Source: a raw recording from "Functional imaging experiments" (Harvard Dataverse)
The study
Two-photon imaging of one mushroom body output neuron type (MBON03, MBON04 or MBON22) in each of 27 tethered adult Drosophila, over five 5-minute trials: alone, before, during, and 1 h and 2 h after a second fly entered. Single- or group-housing is inferred from file labels.

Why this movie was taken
It is trial 4 of 5 for one female inferred to be group-housed, head-fixed on an air-supported ball, 1 h after a second fly entered and still together; its alone trial is the control. Single plane of MBON04 (MBON-beta'2mp-bilateral) neurites, three panels of one field. Top, green: GCaMP6s (calcium). Middle: GCaMP6s dF/F, black (0 or less) through purple and orange to pale yellow (1 or more); F0 is each pixel's 20th percentile in this movie, with dim pixels damped. Bottom, magenta: tdTomato, calcium-insensitive. 300 frames, 1.00 s apart, each the mean of 8 raw frames; 0.311 µm/pixel; orientation unknown. Aligned on tdTomato and smoothed, with edges filled by reflection. Focal drift, deformation and bleaching are uncorrected, so changes shared with tdTomato may not be calcium. The authors excluded the first minute because scan onset appeared to affect fluorescence. No timed stimulus; walking and encounters are not shown.

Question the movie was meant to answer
Does calcium in MBON04 neurites change during this trial, where and when, and is any change absent from tdTomato?

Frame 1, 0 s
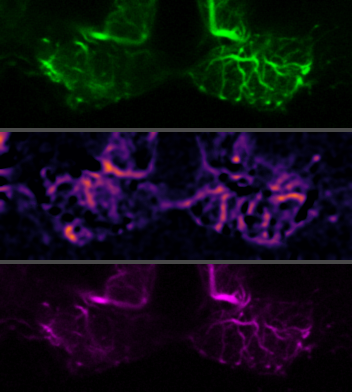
MBON04 is a mushroom body output neuron type with one cell per hemisphere. In other work it is glutamatergic, with sparse dendrites taking Kenyon cell input in the β′2mp zone of the mushroom body lobe, where dopamine neurons adjust those synapses, and dense axons that project to both sides (PMC4273437). The two arbors here could therefore be partly or largely axonal, and one cell could supply both. Synaptic drive and spiking open calcium channels in its neurites; GCaMP6s reports that calcium, slowly enough to blend individual spikes, while tdTomato reports only how much neurite lies in the plane. The trial asks whether prolonged company is accompanied by changes in this output.

The neuron now has moderate, patchy GCaMP6s signal above its own low reference. It is raised along a thick neurite and a few branches in one hemisphere, and along several branches of the more clearly resolved arbor and a strand reaching toward the midline in the other. Because F0 is the 20th percentile, some positive dF/F is expected even at rest. tdTomato outlines the same main neurites, so the brightness difference between hemispheres largely reflects which branches the plane cuts. The dark gaps beside raised branches could come from slight tissue displacement. This is also the scan-onset minute, so I would not yet call this state social activation.

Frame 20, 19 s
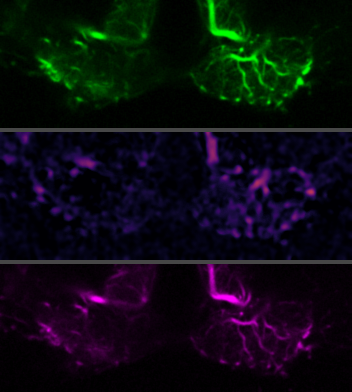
MBON04's neurites have been carried to a slightly different depth rather than switched off. The raised branch pattern persists to about 17 s, then by 19 s is replaced by low, scattered signal. Over the same step, tdTomato also loses the medial part of the main branch and the lateral side branch in the better resolved arbor, while the thick neurite beside it brightens by about a third. Because the calcium-insensitive label changes in the same places, the brain has most likely moved through the imaging plane, perhaps pulled by a body or mouthpart movement that we cannot see here. Much of the opening branch pattern, including the midline strand, therefore reflects which neurites were in plane.

A slower decline is not shared. Between 1 and 17 s GCaMP6s falls by about a tenth through the fine mesh of both arbors, while tdTomato there loses only 2 to 4%. Calcium may have been falling from an early high, but this is the period when laser-scan onset is thought to affect fluorescence, so I would not call it a response or a silencing of MBON04.

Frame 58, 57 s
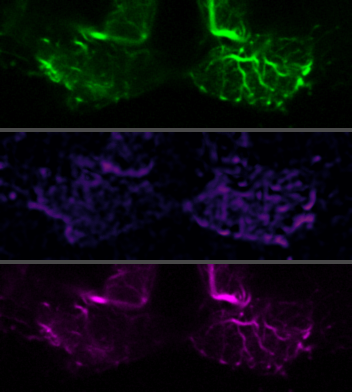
MBON04's brain moves twice in quick succession, then a weak bilateral calcium rise becomes possible. The shift begun at 19 s peaks near 21 s, when the upright thick neurite is about 60% brighter in tdTomato. At 23 to 25 s the opening pattern reappears, with the thick neurite of the dimmer arbor, a few branches and the strand toward the midline raised beside dark gaps. tdTomato brightens at the midline and dims in the upright neurite at the same moments, so this is displacement rather than a calcium burst. The pattern fades through 32 s and is weak by about 34 s.

Beneath it, mesh GCaMP6s is at its lowest relative to tdTomato near 22 to 25 s. It recovers to a raised level in both arbors at 44 to 53 s, by about 15% in the dimmer one and 6% in the other, although tdTomato there does not rise. It dips in both at 55 to 56 s and is partly back by 57 s. This could be a shared calcium change, perhaps from ongoing Kenyon cell input, but scan onset may still contribute and all of it lies in the excluded first minute.

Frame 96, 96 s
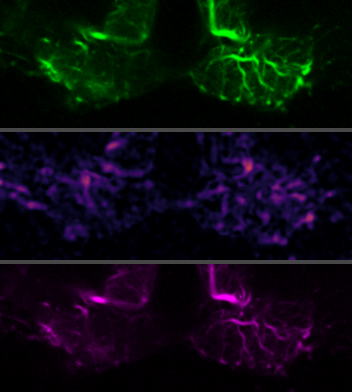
MBON04 shows no large calcium event past the excluded first minute, but weak changes absent from tdTomato come and go between brain movements. The opening pattern returns at 63 s, with the midline strand raised and tdTomato brighter there too. At 68 to 71 s it gives way to a faint GCaMP6s rise through the mesh of both arbors, mostly gone by 76 s. From 78 to 81 s the dimmer arbor loses about a tenth of its mesh signal in both labels, so that darkening is not calcium.

At 82 to 83 s the upright thick neurite and a few branch points stand out, and tdTomato brightens there by about 40%: a shift in another direction. For about a second at 85 s the opening pattern flashes back strongly, with the midline strand brighter and the upright neurite dimmer in both labels.

GCaMP6s climbs in the better resolved arbor from 83 s, just before that flash, and stays up; the dimmer arbor lags until about 92 s, and both are raised at 93 to 96 s. tdTomato is nearly unchanged, so a modest calcium rise is plausible, from Kenyon cell input or drive linked to movement. Nothing here ties it to the other fly.

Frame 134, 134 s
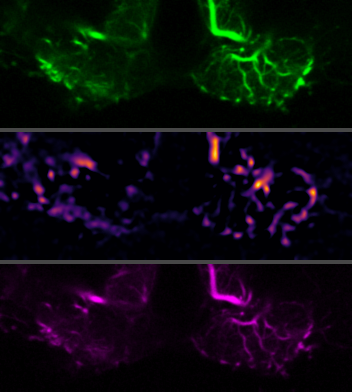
MBON04 gives a shared calcium candidate that falls and returns. At 102 s GCaMP6s is raised through the fine mesh of both arbors; by 115 to 117 s it has dropped by about 6% in the dimmer arbor and 11% in the other. It climbs again from 119 s, by 10% and 16%, to a peak near 124 s, dips at 126 s and is up once more at 128 to 131 s. tdTomato in the same mesh stays within about 2%, so fluctuating calcium is plausible. Because the two sides change together, common Kenyon cell input could drive it, or spikes spreading into the axons that each MBON04 sends to both hemispheres.

Displacement overlaps the low phase. From 112 to 117 s the upright thick neurite brightens beside dark gaps, by up to half in tdTomato, as it does again at 134 s, when the branch junction and lateral rim also stand out. At 134 s tdTomato reveals a link at that junction, loses the curled tip of the thick neurite and dims the horizontal neurite of the other hemisphere. Those sharp branch patterns are therefore movement, as at 82 s; the mesh decline is less easily explained that way, since tdTomato does not share it.

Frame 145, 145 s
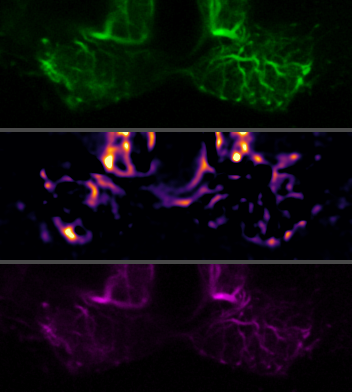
MBON04 passes through a low-calcium stretch that ends with the brain's largest displacement so far. The 134 s pattern holds at 136 s, weakens by 138 s and is largely gone by 139 s, with a faint, partial return at 141 to 143 s. By 139 to 143 s mesh GCaMP6s is 13 to 15% below its 122 to 131 s level in both arbors, while tdTomato there has lost only 3 to 5%. Movement alone should dim both labels alike, so reduced Kenyon cell drive is plausible.

Between 144 and 145 s, within one averaged second, neurites above the dimmer arbor and strands bridging the midline rise sharply. tdTomato gains the same ascending neurites and a midline strand, while the thick neurite of the other hemisphere loses its straight upright segment in both labels. Calcium cannot redraw tdTomato, so a body or mouthpart movement we cannot see probably shifted the brain back toward the opening depth and further. The strands fit a bilateral neuron's crossing processes entering the plane.

In that same second the mesh gains about 6% in the dimmer arbor and 11% in the other, without a tdTomato gain. A calcium rise may therefore accompany the movement, though one displaced frame cannot settle it.

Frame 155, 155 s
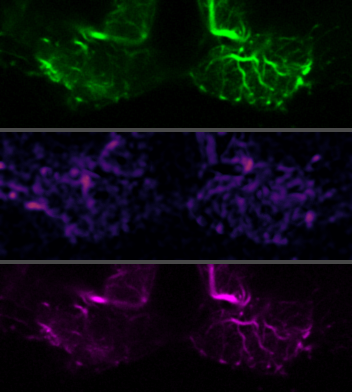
MBON04 springs most of the way back toward its usual depth by 146 s, within about a second, so the abrupt fall in the ascending neurites and crossing strands is recovery from displacement rather than calcium clearance. tdTomato regains part of the upright segment of the thick neurite and loses most of its midline strand. The rest of the return is slower: the midline strand and branches beside dark gaps linger at 147 to 152 s, as at the opening depth, and are nearly gone by 155 s.

A calcium rise probably outlasts the movement. At 146 to 151 s mesh GCaMP6s stands about 13% and 17% above the low stretch before the jump in the dimmer and better resolved arbors, against only 1% and 4% in tdTomato. It is strongest near 150 s, eases slightly by 152 s, and is still raised through both arbors at 155 s, once the upright neurite has its usual brightness. Common Kenyon cell input could do this, or drive tied to the movement itself. The change is small, and settling focus could contribute, but it would have to brighten one label and not the other.

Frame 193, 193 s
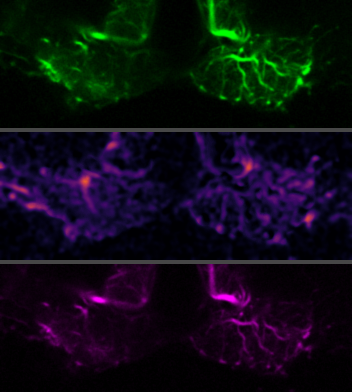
MBON04 goes through another abrupt displacement at 184 s, with a shared calcium dip before it and a rise after it. Smaller shifts come first: the upright neurite brightens in both labels at 156 to 160 s, and the midline strand of the opening pattern returns at 168 s. Mesh GCaMP6s rises to a peak at 176 to 177 s, then falls by about a tenth in both arbors by 182 to 183 s, when the upright neurite is in plane again; tdTomato in the mesh does not fall.

For about a second at 184 s, ascending neurites above the dimmer arbor and strands across the midline reach high dF/F, as at 145 s. tdTomato gains them too and loses the upright segment, so this is movement. The brain has largely sprung back by 185 s, with a midline strand lingering at 187 s.

By 191 to 193 s mesh GCaMP6s is 7 to 11% above its level just before the jump, and tdTomato is unchanged. A branch junction in the dimmer arbor and the curled tip of the opposite thick neurite gain about half, against 10% and nothing in tdTomato. A modest bilateral calcium rise is therefore plausible, from common Kenyon cell input or movement-related drive. Nothing links it to the other fly.

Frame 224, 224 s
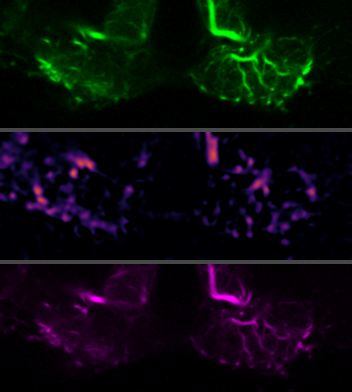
MBON04 probably had a second modest, shared calcium rise before the brain shifted again. The diffuse GCaMP6s rise of 193 s eases by about 5% by 203 s and is weaker and patchy at 209 to 211 s. At 219 s it returns through the fine mesh of both arbors, by about 8% in the dimmer one and 10 to 12% in the other, while tdTomato there gains only 2 to 3%.

The mesh does not simply track depth. The sharp branch pattern is similar at 193 and 214 s, yet the mesh is weaker at 214 s over unchanged tdTomato; the upright thick neurite is raised at both 209 and 219 s, but the mesh rises only at 219 s. This strengthens the calcium reading, perhaps fluctuating Kenyon cell input, though subtle focus changes remain possible.

The 224 s branch pattern is displacement. Isolated branches brighten against dark mesh, while tdTomato brightens the upright neurite by about a third, reveals the junction link, simplifies the curled tip and dims the opposite horizontal neurite, much as at 134 s. Mesh GCaMP6s falls more than tdTomato does, mainly in the better resolved arbor, so some calcium decline may be mixed with the movement, but the two cannot be separated cleanly here.

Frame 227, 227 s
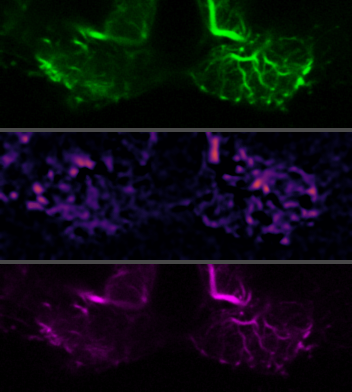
MBON04 eases partway back from its displaced depth, and the fine neurites of its better resolved arbor may gain a little calcium as it does so. The isolated-branch pattern peaks at 225 s, with the upright thick neurite, branch junction and lateral rim strongest. It weakens slightly at 226 s, then more clearly by 227 s. tdTomato keeps almost the same outline, with the junction link still visible and the upright neurite still brighter than usual, so the brain has not fully returned.

At 227 s, within about one second, mesh GCaMP6s gains about 10% in the better resolved arbor against 4% in tdTomato. In the dimmer arbor the mean gain is only about 2% in both labels, so a bilateral calcium rise like those of 193 and 219 s is not shown. Faint signal also appears at the midline, and there tdTomato rises by about as much, roughly 30%. That part is out-of-focus light or movement within the averaged second, making this a weaker candidate than 219 s. Whether the mesh stays raised once focus settles would help separate them.

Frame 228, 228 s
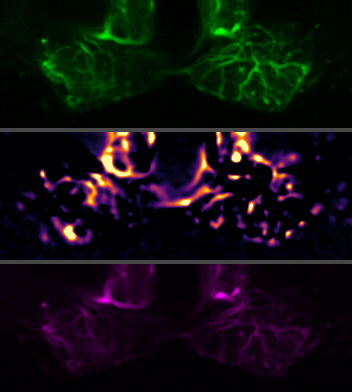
MBON04 has been carried abruptly to a very different depth, in the same direction as at 145 and 184 s but further, so its strongest GCaMP6s changes here are best explained by displacement rather than a calcium burst. Within about one second, ascending neurites above the dimmer arbor and strands bridging the midline reach high dF/F. tdTomato gains the same neurites and a midline strand about 60% brighter than usual, loses more than half of the upright segment of the opposite thick neurite, and shows a different set of branches in the better resolved arbor. Calcium cannot rearrange tdTomato; a body or mouthpart movement probably shifted the brain.

The plane now cuts a process joining the two sides, as expected of a bilateral neuron. The dark gaps in the mesh do not show silencing, because many of those neurites have left focus.

This weakens the 227 s calcium candidate: its faint midline signal lay close to these strands, so that averaged second probably already included the start of the movement.

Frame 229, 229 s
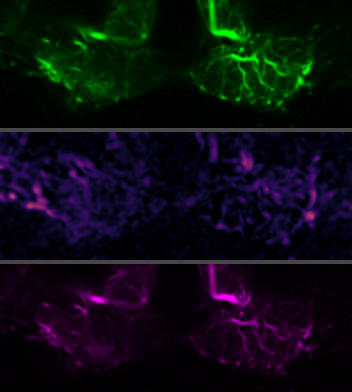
MBON04 has sprung back close to its usual depth within about a second, so the collapse of the strong GCaMP6s pattern is mechanical recovery rather than calcium clearance. The ascending neurites and midline crossing strands fade together, while tdTomato regains the upright segment and curled tip of the thick neurite and the usual branches of the better resolved arbor. So brief an excursion, like those at 145 and 184 s, fits a quick body or mouthpart movement pulling on an elastic brain, though the movement itself is not visible.

Mesh GCaMP6s is now little changed from 227 s. Compared with the displaced seconds before the jump it is about 6% higher in the better resolved arbor, against 2% in tdTomato, and essentially unchanged in the dimmer one, so any calcium rise there is very small. The clearest gain is in faint strands lateral to both arbors, where GCaMP6s is up by a quarter to a third but tdTomato by only 3 to 9%. Calcium in those processes may have risen; incomplete settling explains only part of it. One second after movement, this cannot be assigned to Kenyon cell drive.

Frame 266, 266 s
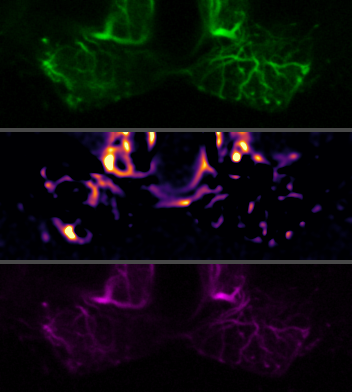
MBON04 has been carried once more toward the depth seen at 145, 184 and 228 s, so the intense GCaMP6s pattern at 266 s is again best read as displacement. Between 265 and 266 s the ascending neurites above the dimmer arbor and the strands crossing the midline rise steeply. tdTomato gains the same processes, while the opposite thick neurite loses its upright segment and the better resolved arbor shows different branches. The cause, perhaps a body or mouthpart movement, is not visible.

The opposite displacement precedes it repeatedly: the upright neurite, branch junction and lateral branches brighten at 237 to 240, 244 to 248 and, with a brief return near 262 s, 255 to 265 s, and tdTomato brightens in that neurite by a fifth to a half.

Calcium may fluctuate underneath. Mesh GCaMP6s is raised in both arbors at 233 to 234 s, dips at 236 to 237 s, recovers by 240 to 241 s and again around 249 to 252 s, then falls by about 8 to 10% by 262 to 265 s. tdTomato in the mesh changes by 2% or less. The high at 240 s and the low at 265 s share the same upright-neurite pattern, so depth alone does not set the mesh level.

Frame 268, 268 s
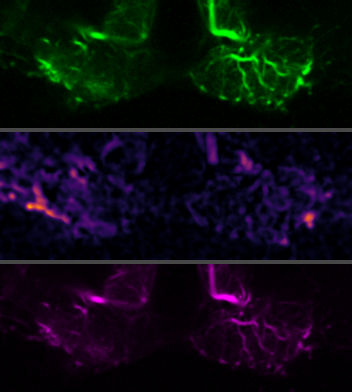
MBON04 has sprung back close to its usual depth by 267 s, so the loss of the intense GCaMP6s pattern is again mechanical recovery, not calcium clearance. The ascending neurites and midline strands dim in both labels, while tdTomato regains the upright thick neurite, its curled tip and the usual branches of the better resolved arbor.

A small shared calcium rise follows a second later. At 267 s mesh GCaMP6s is still near its low level from before the jump. At 268 s it is 10 to 13% above that level in both arbors, while tdTomato in the same mesh is unchanged. The faint strands lateral to both arbors gain about half in GCaMP6s and only about 5% in tdTomato. Because the rise comes after the tdTomato outline has returned, and is barely shared by it, residual displacement is a weaker explanation than calcium. It could come from Kenyon cell input or from drive linked to the movement, and spikes could carry it into both arbors through MBON04's bilateral axons. One second of data cannot show whether it lasts, and the identity of the lateral strands is uncertain.

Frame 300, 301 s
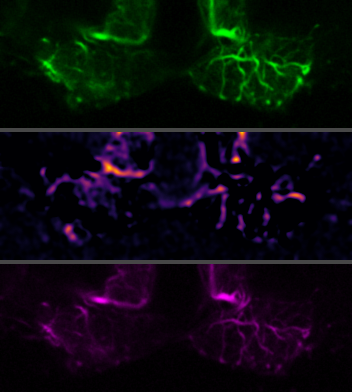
MBON04 gives its largest and longest shared calcium candidate before the brain shifts again. The rise after the last jump peaks at 270 s, and GCaMP6s then falls by 8 to 10% by 273 to 276 s, over stable mesh tdTomato, with a one-second shift of the upright neurite at 275 s. From 276 to 278 s the mesh climbs in both arbors, then holds 10 to 15% above that low from 279 to 292 s, apart from a brief dip at 288 s; tdTomato changes by 2% or less. The lateral strands rise by a fifth to a third without a matching tdTomato gain. A sustained change lasting some 15 s favours fluctuating Kenyon cell or movement-related drive over simple settling.

It eases from 293 s as isolated branches brighten beside dark gaps, with the upright neurite a fifth to a third brighter in tdTomato, so that pattern is displacement. At 301 s the opening pattern returns: the upright neurite dims in tdTomato, while the main branch extends medially and gains a descending branch.

Across the trial, the most defensible calcium changes are weak bilateral fluctuations relative to tdTomato, with lows near 117, 139 to 143, 182 and 262 to 265 s and the longest high at 279 to 292 s. None can be tied to company here.

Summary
MBON04 takes Kenyon cell input through sparse dendrites in β′2mp, where dopamine neurons adjust the synapses, and in other work sends dense glutamatergic axons to both hemispheres (PMC4273437). GCaMP6s should report slow changes in that drive; here brain movement makes the most conspicuous patterns, with a weaker calcium signal beneath.

The plane revisits a few depths, each visible in tdTomato. One, with the midline strand raised, occurs at 0–17, 23–25, 63, 85, 168, 187 and 301 s. Another, with the upright neurite, branch junction and lateral rim raised, occurs at 19–21, 82–83, 112–117, 132–138, 156–160, 182–183, 224–227, 237–240, 244–248, 255–265 and 294–299 s. Abrupt jumps at 145, 184, 228 and 266 s bring ascending neurites and midline strands into both labels for about a second; the brain then springs most of the way back.

Beneath this, mesh GCaMP6s rises and falls in both arbors by roughly 5 to 17% over nearly unchanged tdTomato. Clear lows come at 115–117, 139–143, 182–183, 262–265 and 273–276 s; highs come near 124, 150, 176, 193, 219, 234, 250 and 270 s, with the longest at 279–292 s. These are probably modest calcium changes, perhaps from shared Kenyon cell input or movement-related drive.

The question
Yes, weakly. Calcium in MBON04 probably fluctuates through both arbors on a scale of several to some 15 seconds, and these changes are largely absent from tdTomato. After the first minute, with slow drift removed, GCaMP6s relative to tdTomato varies by only about 4% (standard deviation), and the two sides move together (correlation about 0.9). Depth matters, but the tdTomato pattern predicts only about three-tenths of that variation: similar views at 117, 240 and 265 s have different mesh levels. The strongest dF/F patterns are displacement, not calcium events. No large, sustained activation is seen. The same fly's alone trial also has shared fluctuations, somewhat smaller (about 3%), in a view that need not be identical. So company is not required for them, and without behaviour or more flies no change can be tied to it.

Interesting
1. Both arbors usually change together, as at 124, 139–143 and 279–292 s; around 86–91 s the better resolved one leads. Common Kenyon cell or dopamine input could coordinate a pair of cells, but each MBON04 also sends axons to both sides, so one cell's spikes could reach both arbors. Confidence in the shared change is moderate, in its source low. Labelling or silencing the MBON04 of one hemisphere would separate these.

2. The brain makes similar brief excursions at 145, 184, 228 and 266 s, so one stereotyped act may recur, possibly proboscis extension or a postural effort. I am confident of the displacement but not its cause. Video of the mouthparts and legs, synchronised with imaging, or immobilising the proboscis would identify it.

3. Mesh GCaMP6s tends to be higher after these excursions. Across the five most abrupt ones after the first minute (those four and 85 s), the ratio 2–6 s later is 4 to 12% above that before, more than expected from random times, although at 85 and 228 s the rise starts just before the peak movement. Low calcium usually precedes them, so they may mark a change of state, with movement-related drive reaching MBON04. Confidence is low to moderate: there are five events, chosen afterwards, and the milder displacements of the alone and 2 h trials are not followed by such a rise. Volumetric imaging with behaviour video, and a calcium-insensitive green fluorophore as control, would test it.

